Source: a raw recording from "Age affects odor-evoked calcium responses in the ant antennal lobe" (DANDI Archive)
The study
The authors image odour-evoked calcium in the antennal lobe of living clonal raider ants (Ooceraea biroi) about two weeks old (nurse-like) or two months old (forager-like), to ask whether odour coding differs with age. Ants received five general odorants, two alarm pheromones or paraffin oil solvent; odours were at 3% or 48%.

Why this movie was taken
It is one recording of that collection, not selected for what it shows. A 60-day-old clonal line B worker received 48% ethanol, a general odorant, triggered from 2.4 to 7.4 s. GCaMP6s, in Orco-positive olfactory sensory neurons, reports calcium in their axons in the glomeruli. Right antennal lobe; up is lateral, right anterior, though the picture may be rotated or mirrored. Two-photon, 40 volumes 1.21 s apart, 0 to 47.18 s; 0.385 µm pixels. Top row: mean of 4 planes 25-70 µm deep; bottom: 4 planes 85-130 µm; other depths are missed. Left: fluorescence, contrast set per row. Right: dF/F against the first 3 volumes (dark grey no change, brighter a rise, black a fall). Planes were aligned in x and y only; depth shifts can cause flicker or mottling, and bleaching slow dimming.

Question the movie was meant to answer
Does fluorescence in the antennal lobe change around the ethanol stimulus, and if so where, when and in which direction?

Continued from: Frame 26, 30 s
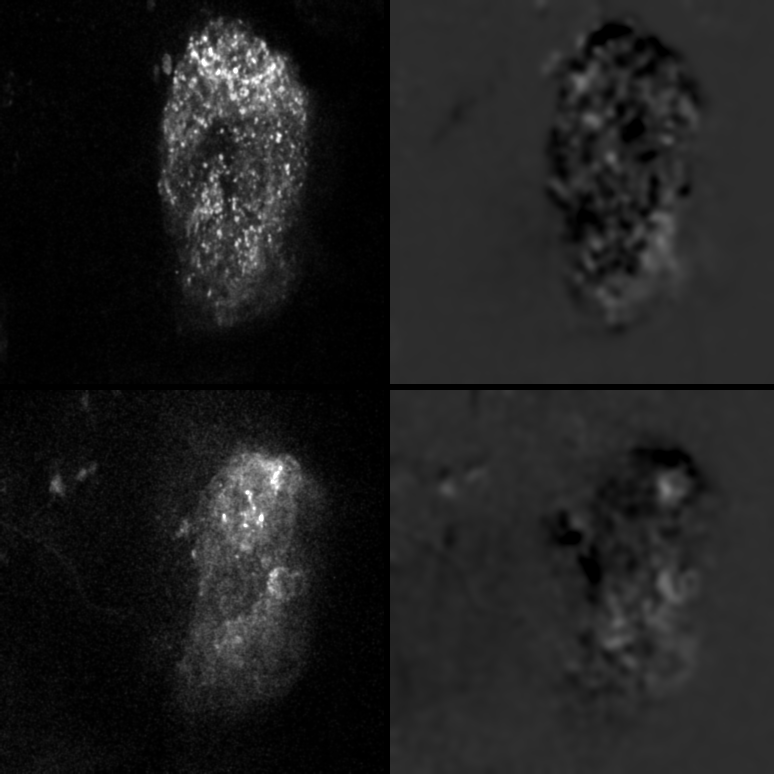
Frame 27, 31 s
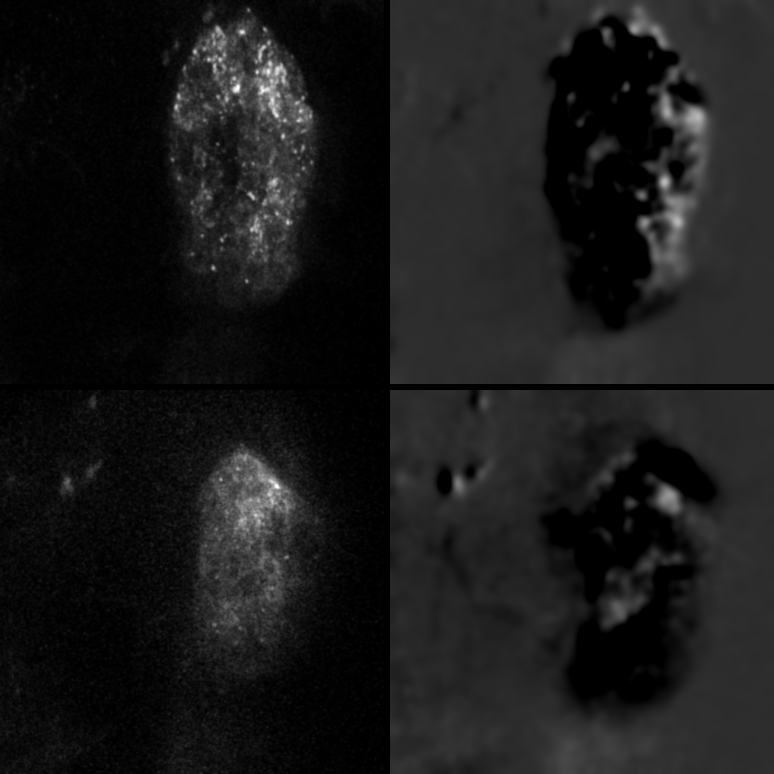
The ant's brain is displaced a fifth time, within one volume, and the push now looks rhythmic: successive onsets are about 2.4, 3.6, 2.4 and 3.6 s apart, the alternation expected from a roughly 3 s cycle sampled every 1.21 s. That regularity favours a repeating pump or contraction, perhaps of gut or head muscle or of haemolymph flow, over irregular struggling, though its source is not visible.

The tissue again adopts the same displaced state. The superficial lobe shifts anteriorly and laterally with its medial tip drawn in and its central gap lengthened, while the deep lobe narrows and loses its glomerulus-sized ring and bright terminal clumps. The glow medial to the lobe returns at both depths.

Falls over most of the lobe beside a rise along the superficial anterior side therefore mark displacement, not silenced axons or odour input. The small deep rises near the anterior-lateral edge and mid-lobe are equally unreliable, and the ethanol territory cannot be judged.

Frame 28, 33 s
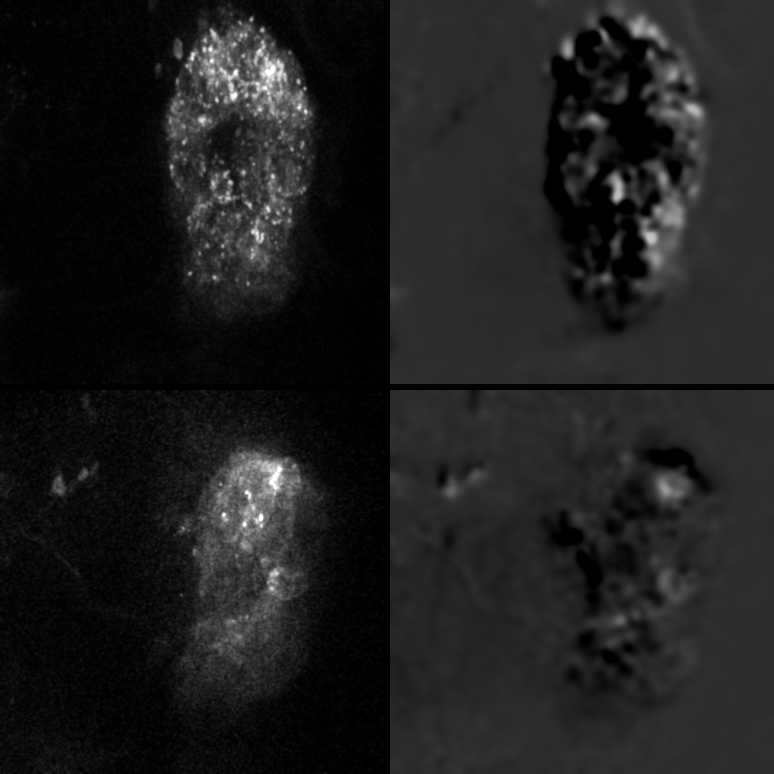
The ant's brain is only partway back from its fifth displacement. The deep planes have regained their bright terminal clumps, glomerulus-sized ring and medial tissue, while the superficial lobe stays anteriorly offset, with falls along its posterior side and rises along its anterior edge. The same split followed the second and fourth pushes, so the brain probably moved back between sampling of the two depths. The first and third pushes, however, cleared within one volume. The pump or contraction may therefore vary slightly in duration, or drift against the 1.21 s sampling.

Most deep falls vanish with the return, again arguing against silenced sensory axons. The anterior-lateral rise reappears as a ring beneath a dark lateral rim, with a weaker ring farther medially. Both reappear as the tissue returns, so a lasting offset remains likelier than odour input. The superficial ethanol territory still cannot be judged.

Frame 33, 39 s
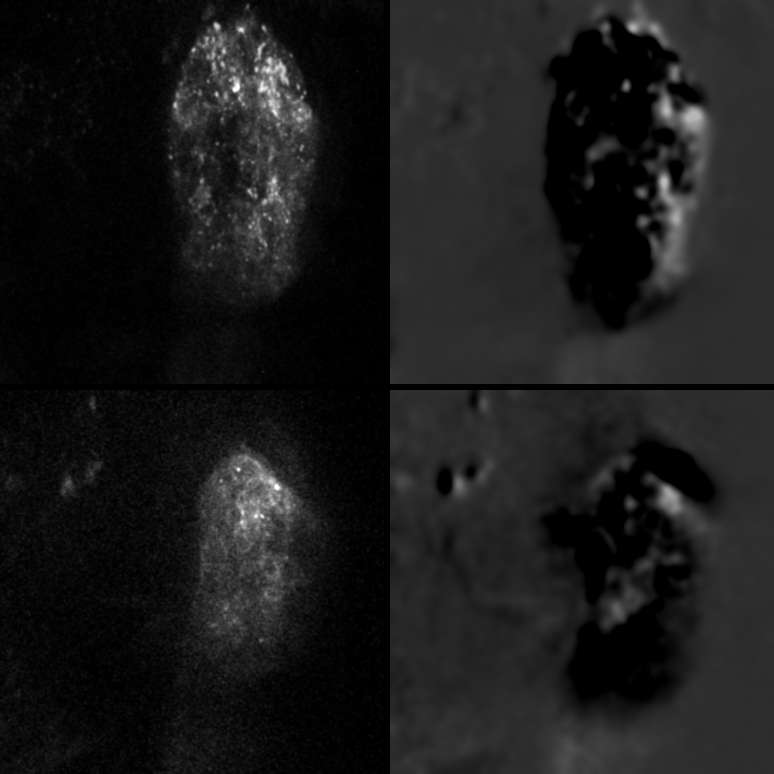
The ant's brain has gone through a sixth push and now enters a seventh, with onsets at 35 and 39 s. The last three intervals are each about 3.6 s, so the strict alternation suggested at 31 s has ended and the cycle has probably slowed slightly from about 3 s. It now spans about three volumes, which explains the repeated sequence: displaced, deep planes restored while superficial ones stay offset, then settled. The 33 and 36 s volumes resemble each other without being identical, as expected if sampling catches nearby phases of a regular pump or contraction. Both show the same ring of terminals beside the central gap, with a compact dF/F rise on its anterior side as at 19 s, so one recurring movement brings the same glomerulus into the planes.

At 39 s the superficial falls cover even more of the medial half than at 35 s, so the push is either stronger or caught nearer its peak. They still do not show silenced sensory axons.

The settled volumes are more informative. At 34 and 38 s the posterior-lateral ethanol territory shows only mottling, so its calcium response is no longer detectable about 27-30 s after offset. The deep anterior-lateral rise persists beneath its dark rim, fitting a lasting offset.

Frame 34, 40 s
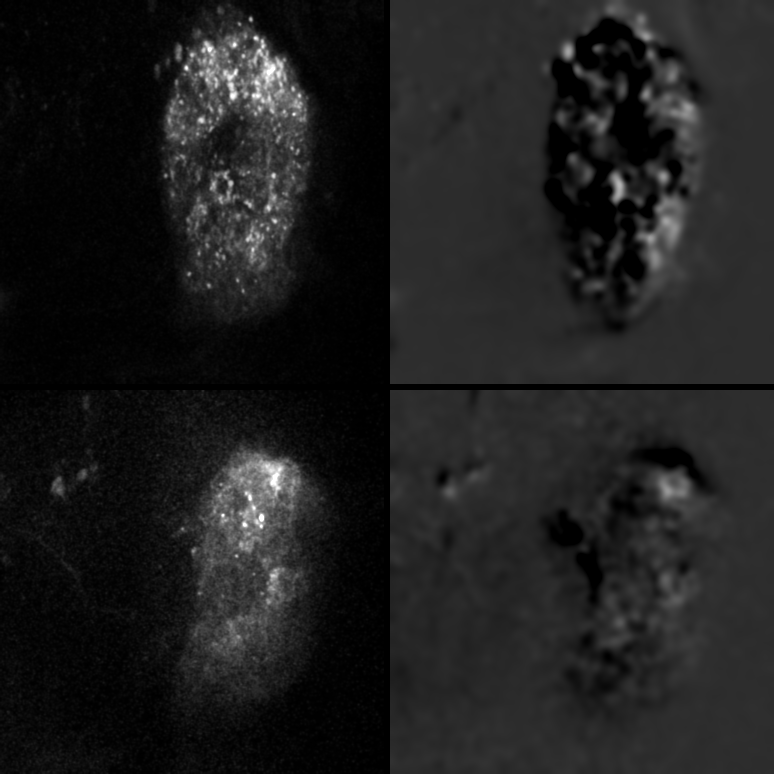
The ant's brain is partway back from its seventh push, with the deep planes ahead of the superficial ones, as after several earlier pushes. The deep lobe regains its medial tissue, bright terminal clumps and glomerulus-sized ring, and its broad dF/F falls shrink to a mottle within one volume. Sensory axons are unlikely to have been silenced and restored together in this way, so displacement remains the better explanation.

The superficial lobe recovers its medial end, but its solid falls only break into a mosaic. A ring of terminals, probably one glomerulus's rim, stands out beside the central gap as it did at 19 and 22 s, suggesting that these planes still cut a different depth.

Two compact falls along the deep posterior edge survive the return. Like the anterior-lateral ring-shaped rise beneath its dark rim, they probably mark a lasting offset, although local inhibition cannot be strictly excluded. The superficial ethanol territory cannot be judged here.

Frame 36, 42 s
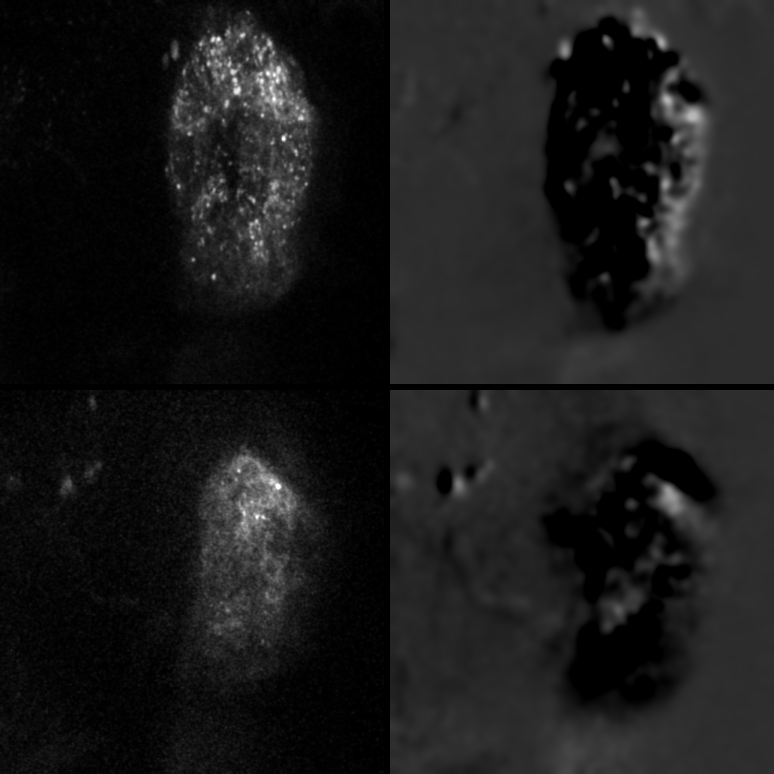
The ant's brain settles at 41 s and is then pushed an eighth time, displacing both depths within one volume. This is the fourth successive interval of about 3.6 s, which supports a regular pump or muscle contraction, although sampling every 1.21 s leaves the exact period uncertain.

In the settled volume, the superficial sensory axons show only mottled rises and falls. Weak spots near the posterior-lateral ethanol territory do not stand out, so no response is distinguishable about 34 s after the trigger closed. The anterior-medial band persists, as do the deep anterior-lateral rise beneath its dark rim and the two deep posterior falls, fitting a lasting offset.

At 42 s the deep lobe loses its medial tissue, ring and most terminal clumps, while the superficial ring disappears and the central gap lengthens. Falls beside a continuous anterior rise, with the medial glow returning at both depths, again indicate displacement rather than silenced axons.

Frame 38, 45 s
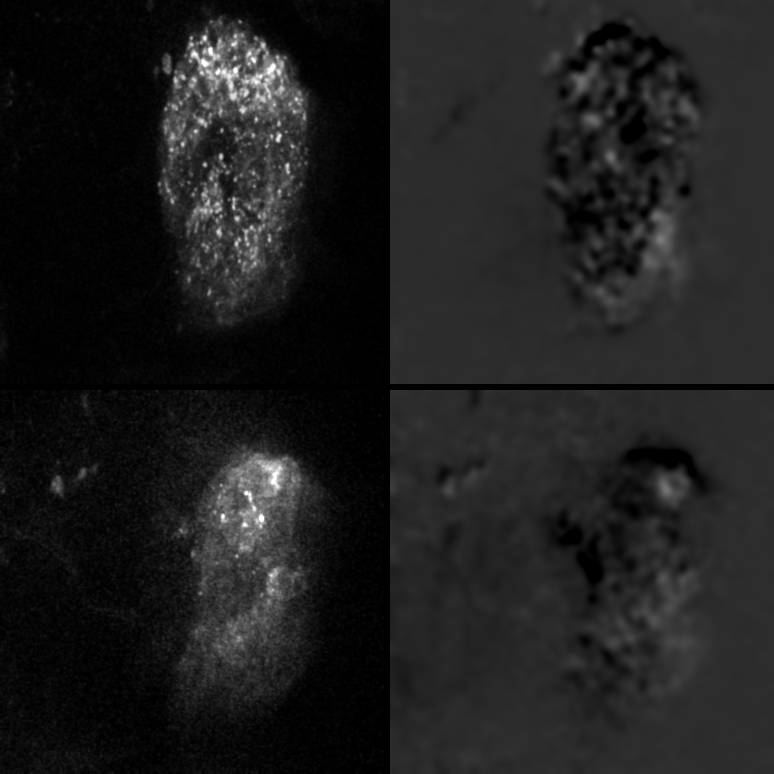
The ant's brain completes its eighth push and settles by 45 s, repeating the three-volume sequence. At 44 s the deep lobe has already regained its bright terminal clumps and medial tissue, while the superficial falls and anterior rise remain as strong as at 42 s. Since the superficial planes show no partial recovery, the brain probably snapped back between sampling of the two depths. The displaced state thus seems to last more than 1.2 s in this push, as a sustained muscle contraction or pressure pulse might.

By 45 s the superficial lobe has its full length again and its solid falls break into fine mottling, so the sensory axons were not silenced. Weak rises near the posterior-lateral ethanol territory match others elsewhere, leaving no distinguishable response about 37 s after the trigger closed. The anterior-medial band, the deep anterior-lateral rise beneath its dark rim and the two deep posterior falls all persist, fitting a lasting offset from baseline position.

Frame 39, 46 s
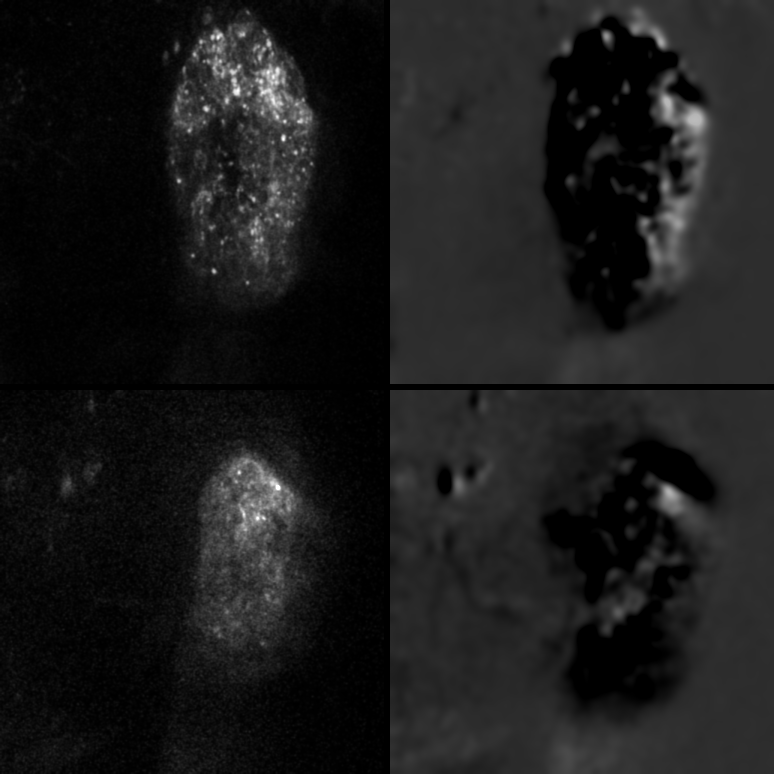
The ant's brain is pushed a ninth time, within one volume. This is the fifth successive interval of about 3.6 s, as a regular pump or muscle contraction would produce, although the source remains unseen and the 1.21 s sampling limits the timing.

Both depths again adopt the familiar displaced state. The superficial lobe moves anteriorly and its medial tip draws in, leaving solid falls behind a continuous anterior rise. The deep lobe narrows and loses its glomerulus-sized ring and medial tissue, while clumps outside it shift anteriorly and the medial glow returns. Sensory axons are therefore being moved through the planes, not silenced or excited along opposite sides of the lobe.

Within the lobe, the posterior-lateral superficial rise from 5 to about 21 s remains the only convincing ethanol response, since it began during the stimulus and preceded the first abrupt push at 19 s. A second ethanol trial in this ant raises the same territory from 5 s, whereas 3-hexanone does not, which fits odour input. Gaps in depth still leave responses in unsampled glomeruli possible.

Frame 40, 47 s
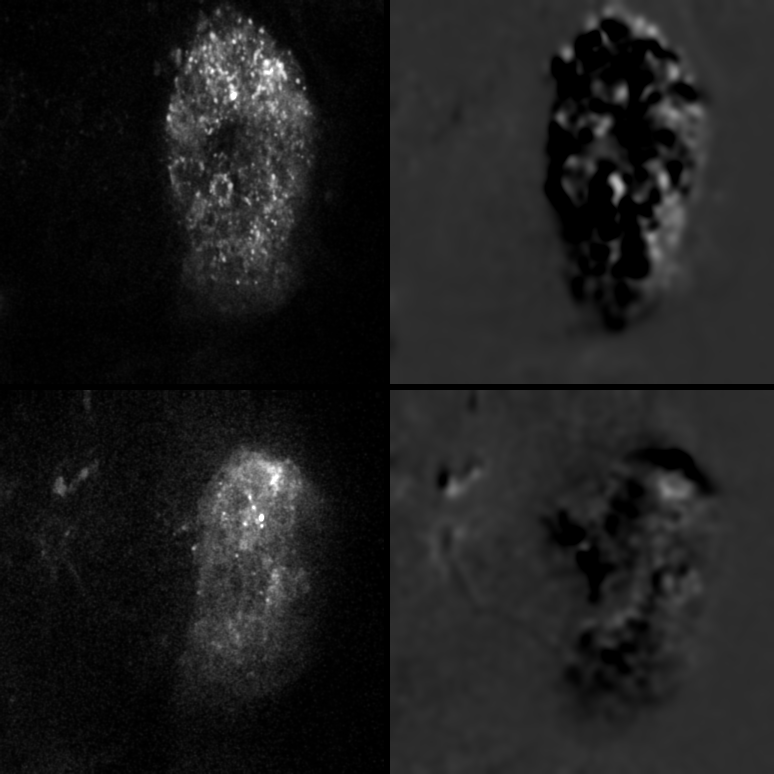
The ant's brain is partway back from its ninth push as the recording ends, with the deep planes again ahead of the superficial ones. The deep lobe regains its medial tissue and terminal clumps and most of its falls fade, while the medial glow disappears. The superficial solid falls break into a mosaic, much as at 40 s but unlike the unchanged falls at 44 s. Each return is therefore probably caught at a slightly different phase, as expected if the pump or contraction is not locked to the 1.21 s sampling.

The ring of terminals, about 7-8 µm across, reappears beside the central gap, and a compact dF/F rise lies on its anterior side. The same rise accompanied the ring at 19, 33, 36 and 40 s and vanished whenever the tissue settled, so one glomerulus's axons are probably moving into these planes rather than taking up calcium.

The deep anterior-lateral rise beneath its dark rim and the two deep posterior falls persist, fitting a lasting offset. No late ethanol response or inhibition can be identified, so the earlier posterior-lateral rise remains the only convincing response within the lobe.

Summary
The antennal lobe receives odour information from antennal sensory neurons. Odorants open their receptor-Orco channels, and the resulting spikes bring calcium into axon terminals within glomeruli. GCaMP6s reports that input, not the projection or local neurons that process it.

At rest, labelled terminals outlined the lobe and dF/F was only mottled. From 5 s, during ethanol (2.4-7.4 s), axons in one small posterior-lateral superficial territory took up calcium. The rise reached about 48% at 8 s, fell to 29% by 12 s and then faded slowly, from 24% to 19% between 13 and 18 s, while most of the lobe showed no clear response. Fine processes deep and posterior to the lobe also brightened from about 4 s and faded later; they may carry calcium too, but their cell type is unknown. A deep anterior-lateral rise appeared at 11-12 s and persisted, but came to look more like a positional offset.

From 19 s the brain was seen pushed abruptly nine times, at first about every 3 s and later every 3.6 s. Each push turned much of the lobe dark in dF/F and then largely reversed, so tissue was moving through the planes rather than axons falling silent. The source, perhaps muscle or haemolymph pressure, was not visible.

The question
Yes, in one place. Fluorescence rose in a compact posterior-lateral superficial territory from 5 s, peaked at 8 s just after the trigger closed, and remained 14% up at 21 s, when no comparable area of the superficial lobe exceeded 7%. By 27 s it could not be told from its surroundings, and settled volumes at 34, 38, 41 and 45 s show no distinguishable response. Its onset during the stimulus, fixed place and start before the first abrupt push indicate a sparse excitatory ethanol response. A second 48% ethanol trial in the same ant raised the same territory at the same time, to about 37%, while 3-hexanone did not, so the rise is very probably odour-specific, although no solvent trial was available to compare.

The widespread falls at 19, 28 and 39 s, and their partial reversal at 47 s, reflect movement. No inhibition is established. The deep late rise is unconvincing, and glomeruli at unsampled depths could have responded.

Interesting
1. Rhythmic brain movement began about 12 s after odour offset and continued to the end. It could reflect gut or head-muscle contraction or a haemolymph pump. A similar train, with onsets 2.4-4.8 s apart, began about 18 s after offset in this ant's second ethanol trial, but its 3-hexanone trial showed only isolated shifts, one other ant given ethanol showed none of these pushes, and brief shifts also occurred before odour. I am confident of the movement, but not of its cause or any link to ethanol. Faster imaging with simultaneous video of head and abdomen, across ethanol and solvent trials, would test this.

2. The response outlasted the stimulus by more than 10 s, and a similar tail followed in the second ethanol trial. Lingering vapour, sustained receptor firing or slow calcium clearance could explain it; in another ant, Camponotus fellah, projection neurons downstream also return to baseline over several seconds after odour [PMC2841603]. Confidence is high for the rise and the tail, low for the tail's cause. Measuring vapour with a photoionisation detector and recording from sensilla would separate these.

3. Fine processes posterior to the lobe brightened with ethanol in both trials from this ant, and branched processes did so in one of two other ants. This may be calcium in labelled neurons outside the lobe, moderately likely, though odour-locked movement could contribute. Tracing these processes in fixed brains and imaging them through a structural second label would decide.

4. A ring of terminals, about 7-8 µm across, appears beside the central gap at 19, 22, 33, 36, 40 and 47 s, suggesting that Orco axons occupy the rim of this glomerulus more densely than its core. This is fairly likely, though a single optical slice could mislead. High-resolution stacks of fixed brains, with synaptic and projection-neuron labels, would show whether the core holds other neurites.

